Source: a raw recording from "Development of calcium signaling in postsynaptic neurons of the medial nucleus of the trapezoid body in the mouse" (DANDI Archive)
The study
The MNTB is an auditory brainstem relay of glycinergic neurons, each driven by a giant glutamatergic synapse, the calyx of Held. Calcium was imaged in brainstem slices from mice aged one day to three weeks, spanning hearing onset (about day 12), during transmitter receptor agonists or electrical stimulus trains.

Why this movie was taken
It is one of many recordings made to compare ages and stimuli; this animal's file also lists 10 and 50 Hz movies. Slice from a female mouse, postnatal day 21, stimulated at 100 Hz; stimulus times are not stored. Widefield GCaMP fluorescence, brighter as calcium rises. Left: fluorescence, uncorrected for bleaching. Right: dF/F against each pixel's running 40 s median after removal of a linear trend, black -4.0% to white +12.1%; slow changes are suppressed. Paired light and dark edges suggest movement; bands or uniform shifts may be optical. 97 frames, about 2 s apart, 0 to 192.2 s on the clip's clock; one in two of raw frames 31-223 of 240, so brief events may be missed. Pixels binned 4x4; no motion correction; no scale. The recording was not chosen for its content and may be uneventful.

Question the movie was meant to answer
Does calcium in MNTB cells change with 100 Hz stimulation at this age, and if so where, when and how much?

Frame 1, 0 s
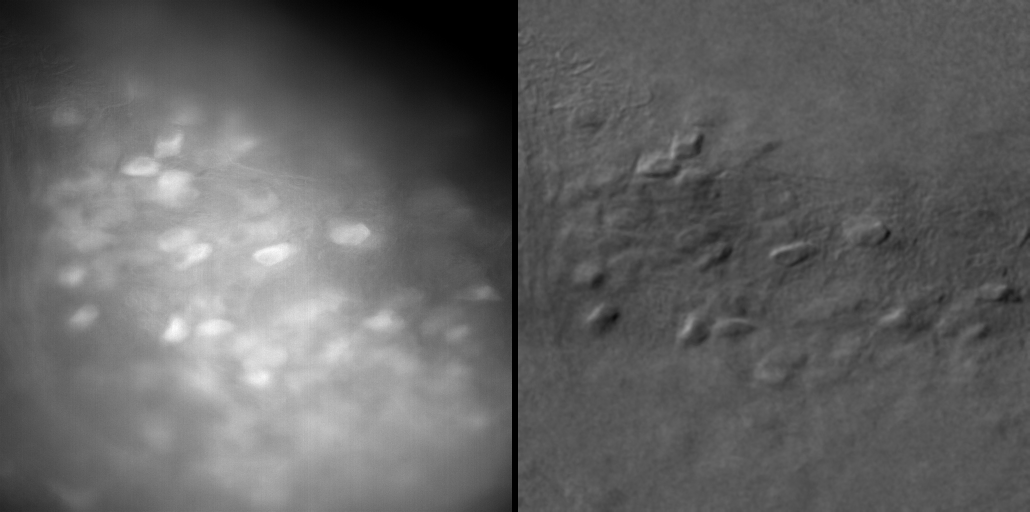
Neurons of the medial nucleus of the trapezoid body (MNTB) turn excitation into inhibition: each receives glutamate from one giant calyx of Held and releases glycine onto other auditory brainstem nuclei. A presynaptic spike normally opens AMPA receptors strongly enough to fire the cell almost one for one. Calcium can then enter through voltage-gated channels and NMDA receptors, while buffers, pumps and mitochondria clear it. In other work, hearing-age MNTB neurons lose much of their NMDA current, gain fast potassium channels that shorten spikes, and buffer calcium well. At P21, about nine days after hearing onset, a 100 Hz train may therefore raise somatic calcium only modestly, and this recording tests that.

GCaMP picks out perhaps fifteen to twenty compact oval somata, probably principal neurons, above a haze from deeper cells and neuropil. Their brightness reflects indicator expression, focal depth and resting calcium together, so the brightest cells need not be the most active. No soma shows a convincing uniform rise above its running baseline. Most carry a light edge opposite a dark one, which indicates that the slice sits slightly displaced from its median position. The population looks unstimulated or unresponsive so far, though one frame cannot separate these, and displacement could hide small changes.

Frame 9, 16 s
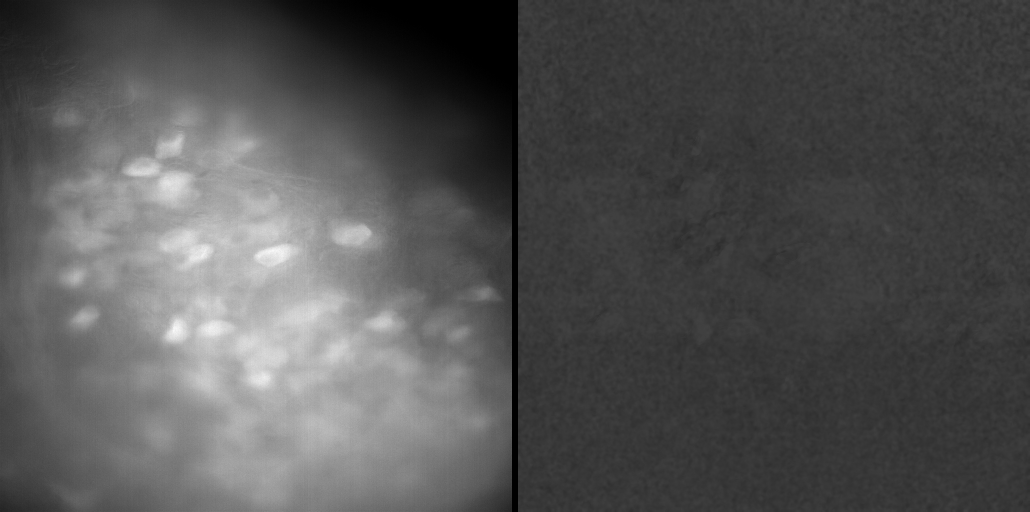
The MNTB neurons stay at a steady calcium level, as expected for cells receiving little or no synaptic drive. The somata keep their relative brightness, and by 16 s none stands out from the surrounding neuropil in dF/F. In other work, low-threshold Kv1 channels help keep mature MNTB neurons silent between calyceal inputs, and slicing removes the cochlear drive that would normally make them fire. Both probably contribute to this quiet baseline, although subthreshold activity or single spikes could go undetected here.

The main change is mechanical: the paired edges around the somata persist at 2 s, are mostly gone by 6 s, and then stay faint while the cells settle slightly to one side. Calcium clearance would have dimmed whole somata, so this supports the earlier reading of displacement. Broad faint bands that reverse between frames cross cells and neuropil alike, so they are probably optical. A 100 Hz response is not evident yet, and whether a train has been delivered remains unknown.

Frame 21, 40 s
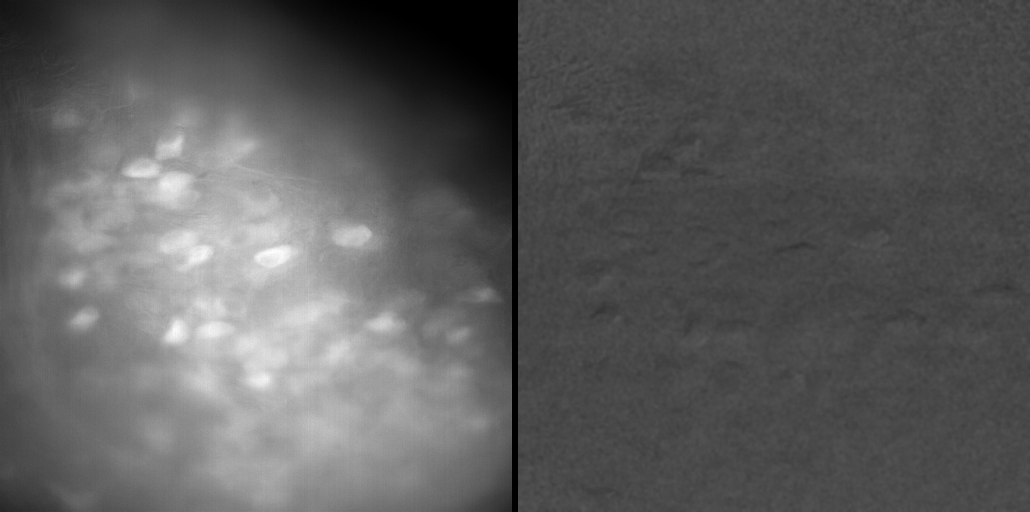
The MNTB neurons still hold calcium close to baseline, with no sign that a train has recruited them. If calyces were driving a soma at 100 Hz, calcium entering through its membrane should spread through the cytoplasm within a fraction of a second and brighten the whole cell body. No soma does this between 16 and 40 s, and their relative brightness is unchanged.

The slice, however, moves again. At 32 s many somata, and fibres between them, gain a light edge on one side and a dark edge on the opposite side. This relief is largely gone by 36 s, and a faint opposite shift remains at 40 s. Swelling cells would instead brighten around their whole rim, so the tissue probably shifted as a block, perhaps from bath flow or stage drift. The band at 24 s has straight borders that cut across cells and neuropil, so it is not synaptic recruitment. Either no train has arrived, or the responses are too small or brief to resolve here.

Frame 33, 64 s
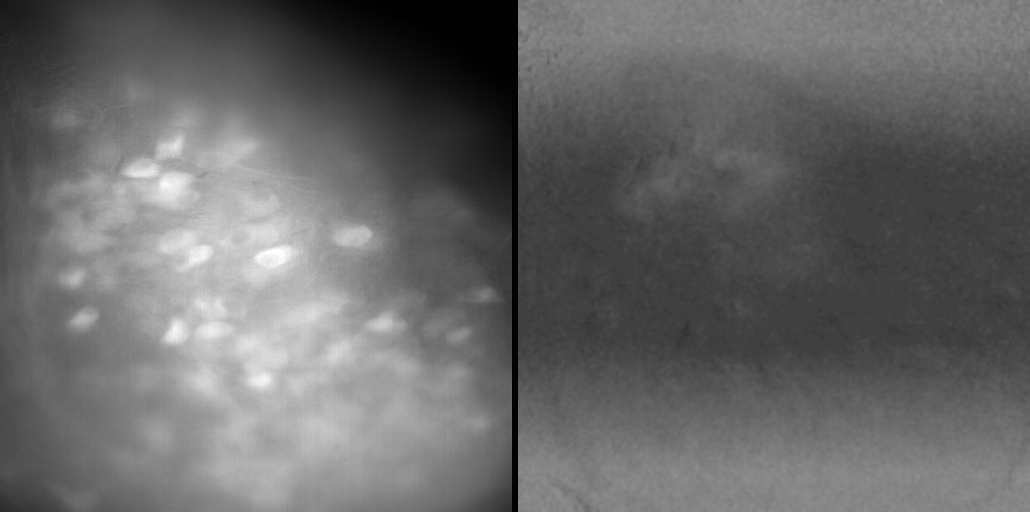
A group of cells and the surrounding neuropil on one side of the MNTB may now be gaining calcium, the first candidate response in this recording. Around the upper cluster of bright somata and the fibres beside it, dF/F is weak and mottled at 60 s, then forms an irregular patch about 2% above baseline at 64 s. Unlike the earlier displacement, the patch lacks consistent paired edges, and its outline follows tissue. It is diffuse, however, with no single soma sharply filled, so the signal probably comes from neuropil, deeper cells or both, and a focus shift remains possible. If it is calcium, stimulated axons may be driving only some of the cells, perhaps those whose inputs survived slicing.

The stronger brightening along two opposite margins has straight borders and crosses even the dark area beyond the nucleus, so it is probably optical. Most other somata stay near baseline. With stimulus times unknown, this rise cannot yet be tied to a train.

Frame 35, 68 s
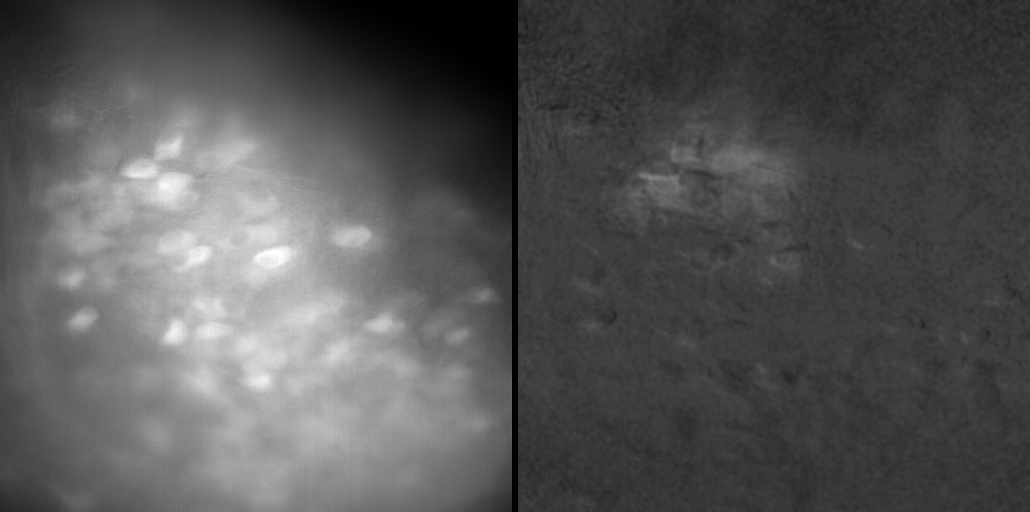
The local calcium rise now looks more credible: cells or neuropil around the upper cluster of MNTB somata stay brighter than the rest of the nucleus from 64 to 68 s. The patch outlasts the broad optical bands, still present at 66 s and gone by 68 s, and sits about 2-3% above its surroundings. It remains diffuse, and one of the brightest somata inside it brightens less than the tissue beside it. The signal therefore probably comes largely from dendrites, axons or out-of-focus cells. A rise lasting seconds could reflect calcium built up by a train faster than it is cleared, with slow GCaMP decay adding to it, but a local focus change could also last this long.

The slice also shifts: paired edges appear around scattered somata at 66 s and partly persist. The sharpest streaks within the patch, beside the somata, are thus probably displacement rather than strong firing. Most other neurons remain near baseline, so any recruitment is partial, and its link to 100 Hz stimulation is unproven.

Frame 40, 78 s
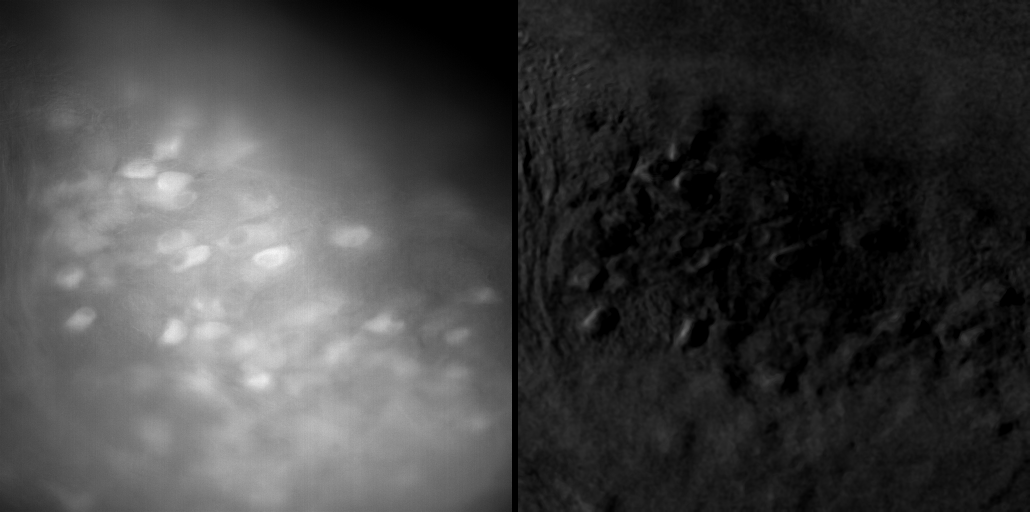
The MNTB neurons still show no clear response to a train, and the candidate calcium rise cannot be separated from tissue movement. The patch around the upper cluster holds nearly steady through 72 s, then is masked in dF/F from 74 s as the slice moves. In the fluorescence itself it stays about 1.5-2% above neighbouring tissue through 76 s, so it has not been cleared. Weak, sustained calcium entry could hold it there, but a lasting local change in focus or tissue shape would do so more simply than the train considered at 68 s.

From 74 s, somata and fibres across the nucleus share a light edge on one side and a dark edge on the other, so the tissue has shifted together. A few central somata show clearer rims around dimmer interiors, probably nuclei that largely exclude GCaMP, which suggests that focus changed too. By 78 s, cells and neuropil have dimmed together, in places to about 4% below baseline. This is probably mostly defocus plus an optical drop, not a synchronous fall in calcium, although a small fall cannot be excluded.

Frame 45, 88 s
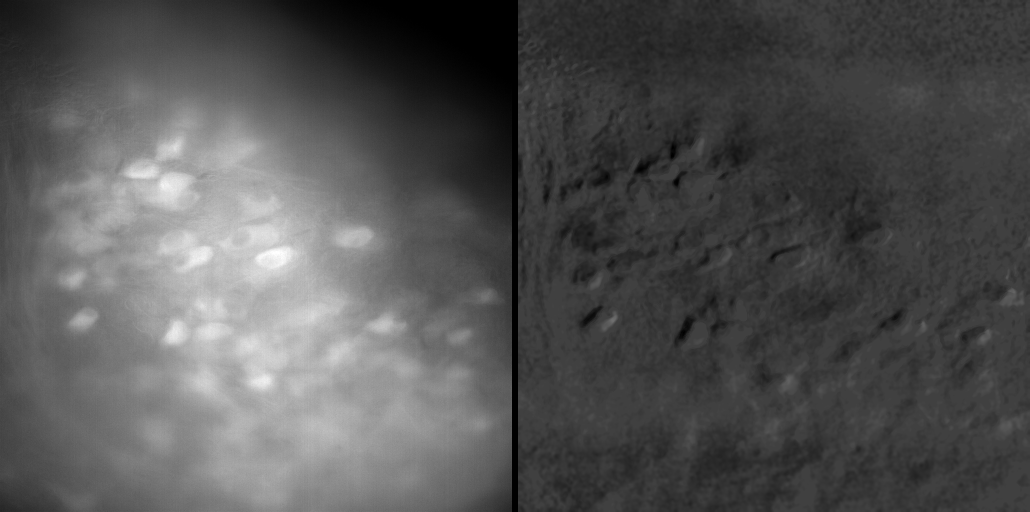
The MNTB neurons and surrounding neuropil return toward baseline brightness without any soma showing a train-like calcium rise. The dimming deepens slightly around the centre of the nucleus by 80 s, holds through 82 s, then lifts; by 88 s most tissue is near 0% dF/F. Evoked calcium should rise above baseline and then decay, so this recovery from a dip is not evidence of calyceal drive.

The tissue also moves back. The paired edges largely vanish at 84 s, then reappear with reversed polarity at 86-88 s, so somata have passed their median position and shifted the other way. The bright crescents on several cells are therefore probably displacement, not local calcium entry.

A diffuse dim area outlasts the edges at 84 s, so sideways movement alone does not explain it. Residual defocus or altered light scattering is plausible, and a small calcium fall cannot be excluded. Simultaneous brightening beyond the nucleus points to an additional optical component.

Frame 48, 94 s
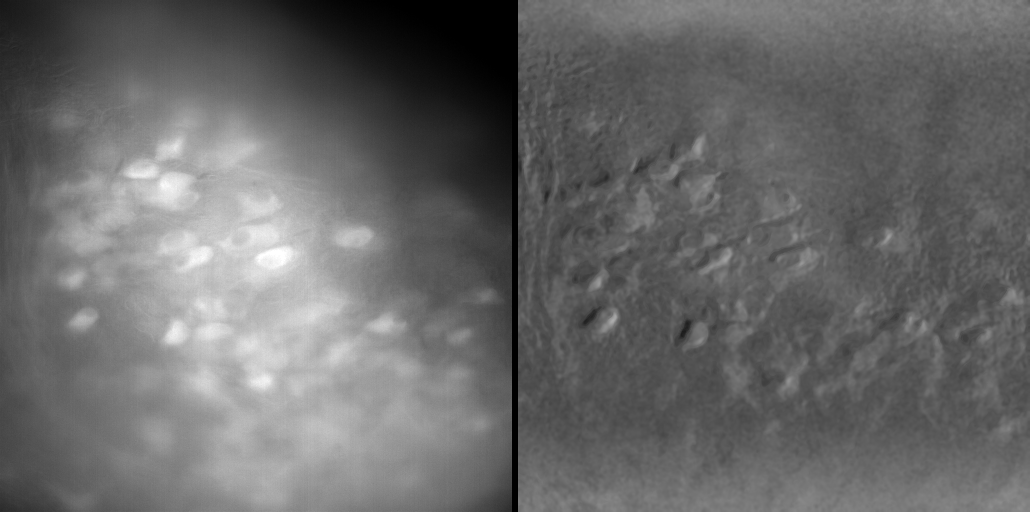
Several MNTB somata gain fluorescence as the nucleus recovers from its dip, but changing focus explains most of this better than firing. From 90 to 94 s, two central cells and the blurred group beside the upper cluster gain up to about 1% on the tissue around them, and the same cells become more sharply outlined. The well-focused upper-cluster somata keep their contrast with their surroundings, and the slice barely moves sideways. Calcium entry should brighten a soma without sharpening it, so these cells are probably coming into focus, although calcium could add to the gain.

The tissue bordering the upper cluster is a second candidate: its excess over distant tissue grows from about 2% at 92 s to 4% at 94 s. If a train has begun, calyceal glutamate would fire these neurons repeatedly, and calcium entering through voltage-gated channels could accumulate faster than buffers and pumps clear it.

Areas beyond the nucleus also brighten by about 2% in dF/F, most strongly in straight-bordered margins, so part of the rise is probably optical. Whether the local excess persists and then decays should help separate these explanations.

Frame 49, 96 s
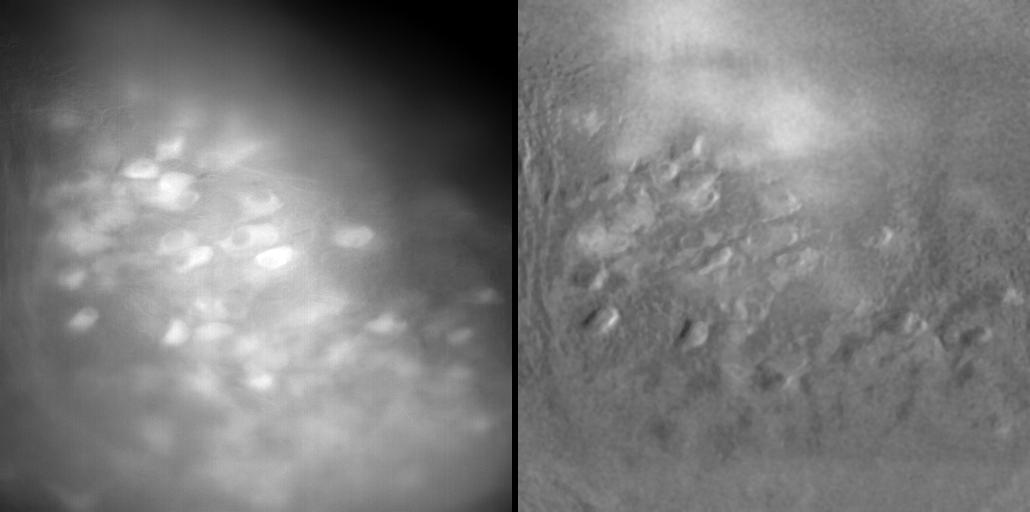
Tissue bordering the upper cluster of MNTB somata brightens abruptly, giving the strongest candidate calcium response so far. Between 94 and 96 s, a smooth, irregular cloud appears there at roughly 8-9% dF/F, and its excess over distant tissue jumps from about 4% to 9%. The rest of the inner nucleus rises by 2-3%, but distant tissue by less than 1%, so this is a regional event rather than a uniform optical step. The cloud lacks paired edges and the slice hardly moves, so sideways displacement cannot explain it. If it is calcium, it probably comes from neuropil, axons or cells below focus, perhaps where stimulated fibres were recruited together. A blurred cell group beside the cluster also brightens.

The in-focus somata do not share this jump: most stand only slightly above their surroundings, and several lower cells lose contrast.

The timing fits a train. Two other 100 Hz recordings in this dataset first show abrupt brightening at 92 and 94 s on the same clock, so stimulation probably fell in about this window. Those slices also moved or refocused then, so timing alone does not prove calcium; light scatter or deformation could also produce a diffuse cloud. Its persistence, spread and decay will be the test.

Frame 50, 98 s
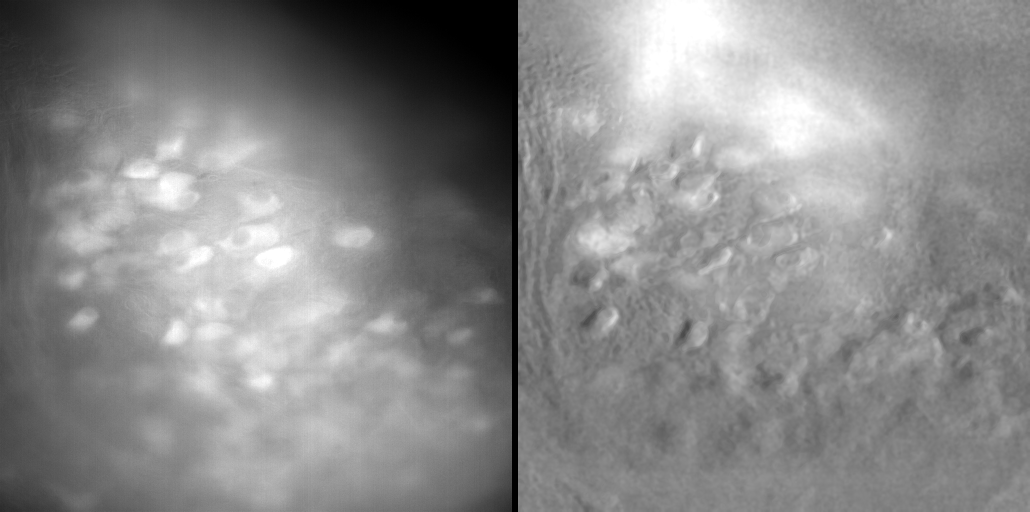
A stimulus-linked rise is now the better explanation for the cloud bordering the upper cluster of MNTB somata, and calcium is its leading candidate source. Between 96 and 98 s the tissue there brightens further in the same place, with two lobes reaching at least 12% dF/F, the limit of the display, and a weaker extension toward the central cells. Its fluorescence is now about 11% above its 90 s level. The blurred cell group to one side brightens by about as much. Tissue far from the cloud gains less than 1% in these 2 s and the slice hardly moves, so neither a uniform optical step nor sideways movement explains the growth, though local focus or scatter still could.

Calcium still building after 2-4 s would fit repeated firing, with entry outpacing clearance and GCaMP summing the result. The smooth outline suggests axons, dendrites or deeper cells, whose light scatters on its way out. The in-focus upper-cluster somata have risen 5-6% since 90 s, slightly less than the tissue around them, so scattered light alone could account for their gain. Their inputs may have been cut or unstimulated, or they may buffer calcium well. The link to a 100 Hz train rests on the matching time in other recordings, not on a stored stimulus time.

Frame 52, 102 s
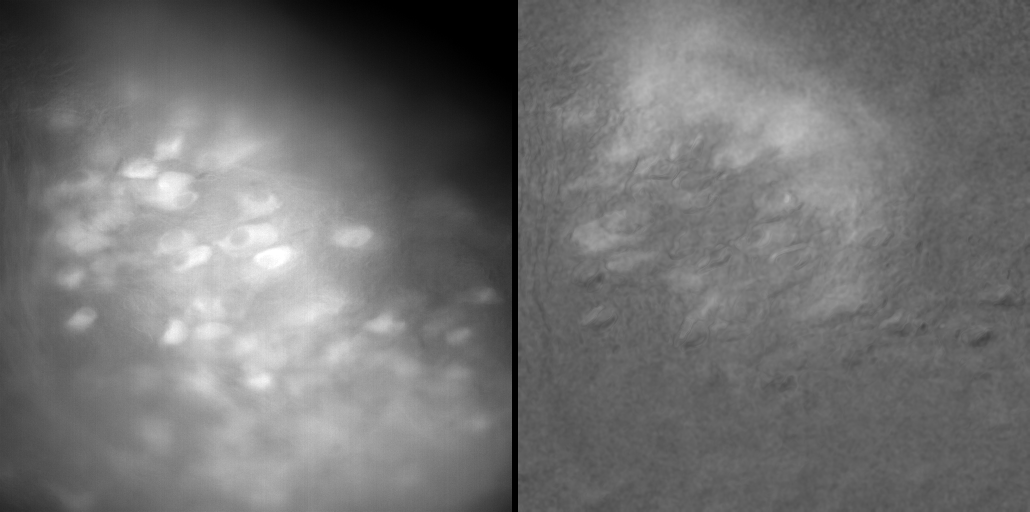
The tissue bordering the upper cluster of MNTB somata now behaves as if calcium is being cleared after a peak near 98 s. The cloud falls to roughly 8% dF/F at 100 s and 6% at 102 s. Part of this is a tissue-wide drop of about 2%, but in the fluorescence itself its excess over distant tissue also falls, from about 11% to 8%. A graded fall over seconds fits pumps, exchangers and mitochondria removing calcium, with GCaMP's own decay adding to it.

The slice jolts at 100 s, giving somata paired edges that mostly vanish by 102 s, yet the cloud survives both. Sideways movement therefore does not make the cloud, although slow refocusing could also decay this way.

The remaining signal forms an arc past the central cells, perhaps following fibres or dendrites. The blurred cell group to one side stays modestly bright, as do a few central somata, but most upper-cluster somata barely exceed their surroundings. Any response is therefore regional, and a train ending around the peak is only a guess.

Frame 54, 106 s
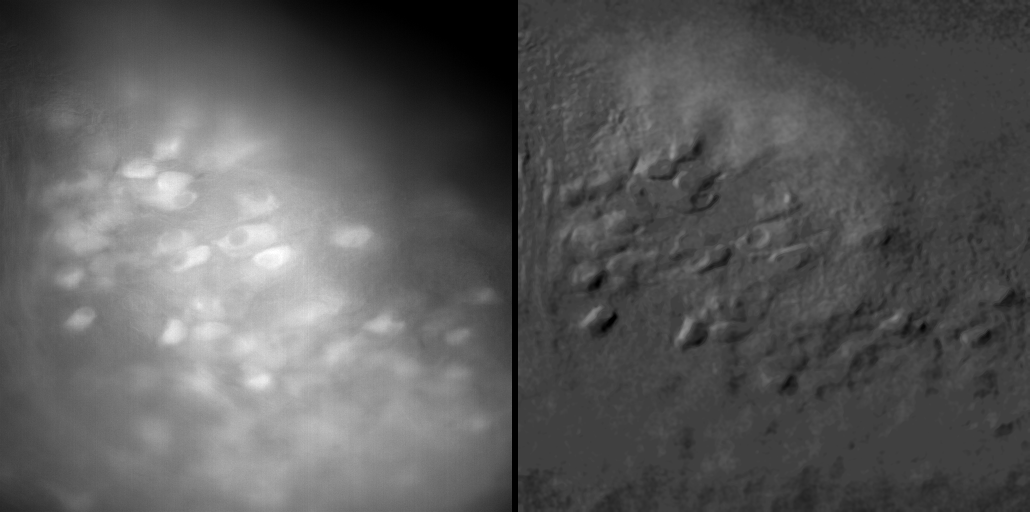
The tissue bordering the upper cluster of MNTB somata continues to lose signal, as if calcium were still being cleared, but its recovery is slowing. Its cloud falls from about 6% dF/F at 102 s to 3-4% at 104 s and about 2% at 106 s. Much of that is a tissue-wide drop of about 2%, probably optical: in the fluorescence itself, the cloud's excess over distant tissue shrinks only from about 8% to 6%, and it was about 2% just before the abrupt rise. Fast buffering and extrusion followed by slower mitochondrial release could give such a tail, but slow refocusing could too.

The arc toward the central cells fades in dF/F, and the blurred cell group to one side is now hard to separate from movement. The slice shifts again from 104 s, giving somata throughout the nucleus a light edge opposite a dark one. The bright crescents and partial ring around a central cell's nucleus are therefore probably displacement, not new calcium entry. No soma fills uniformly, so a somatic response to a train remains undemonstrated.

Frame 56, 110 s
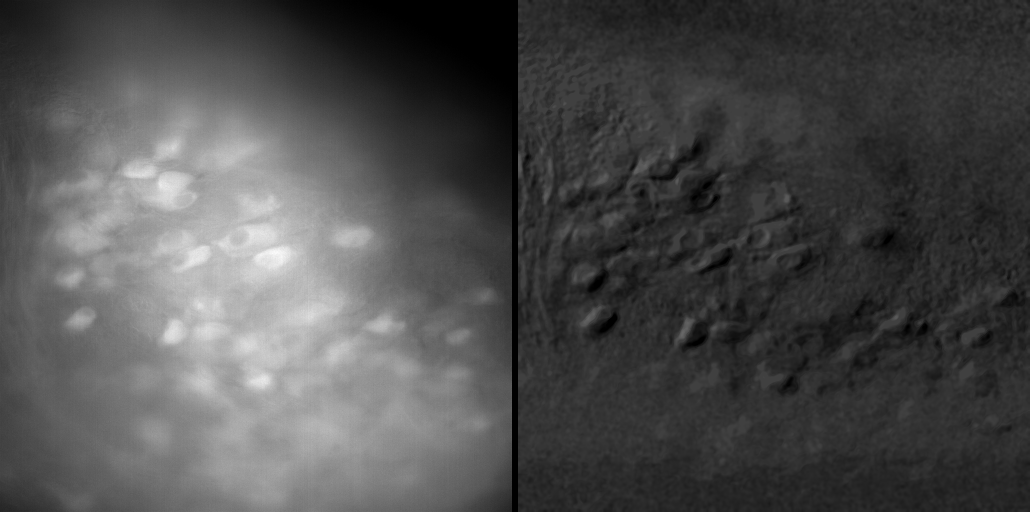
The decline in the tissue bordering the upper cluster of MNTB somata is levelling off above its starting point. Its dF/F fades from about 2% at 106 s to near or below 0% at 110 s, but the surrounding tissue drops too. In the fluorescence itself, the cloud still exceeds distant tissue by about 5%, compared with 6% at 106 s and 2% at 92 s. The shared dip extends beyond the nucleus and accompanies another slice shift, so it is probably optical, not calcium falling below rest.

The rise therefore seems to have two parts: one that halves about 4 s after the peak, and one that remains. GCaMP releases calcium at about 1-5 per second at 20 °C (PMC5138832), so even the quick part probably reflects slow clearance, continuing activity or focus. The remainder could be lasting calcium elevation, but a changed focal plane would hold it more simply.

The somata show no matching rise and decay. Their paired edges keep the same polarity through 110 s, so the slice remains displaced, and the dark patch on the blurred cells to one side is probably part of that shift. The response, if real, stayed regional and mostly outside the in-focus cell bodies.

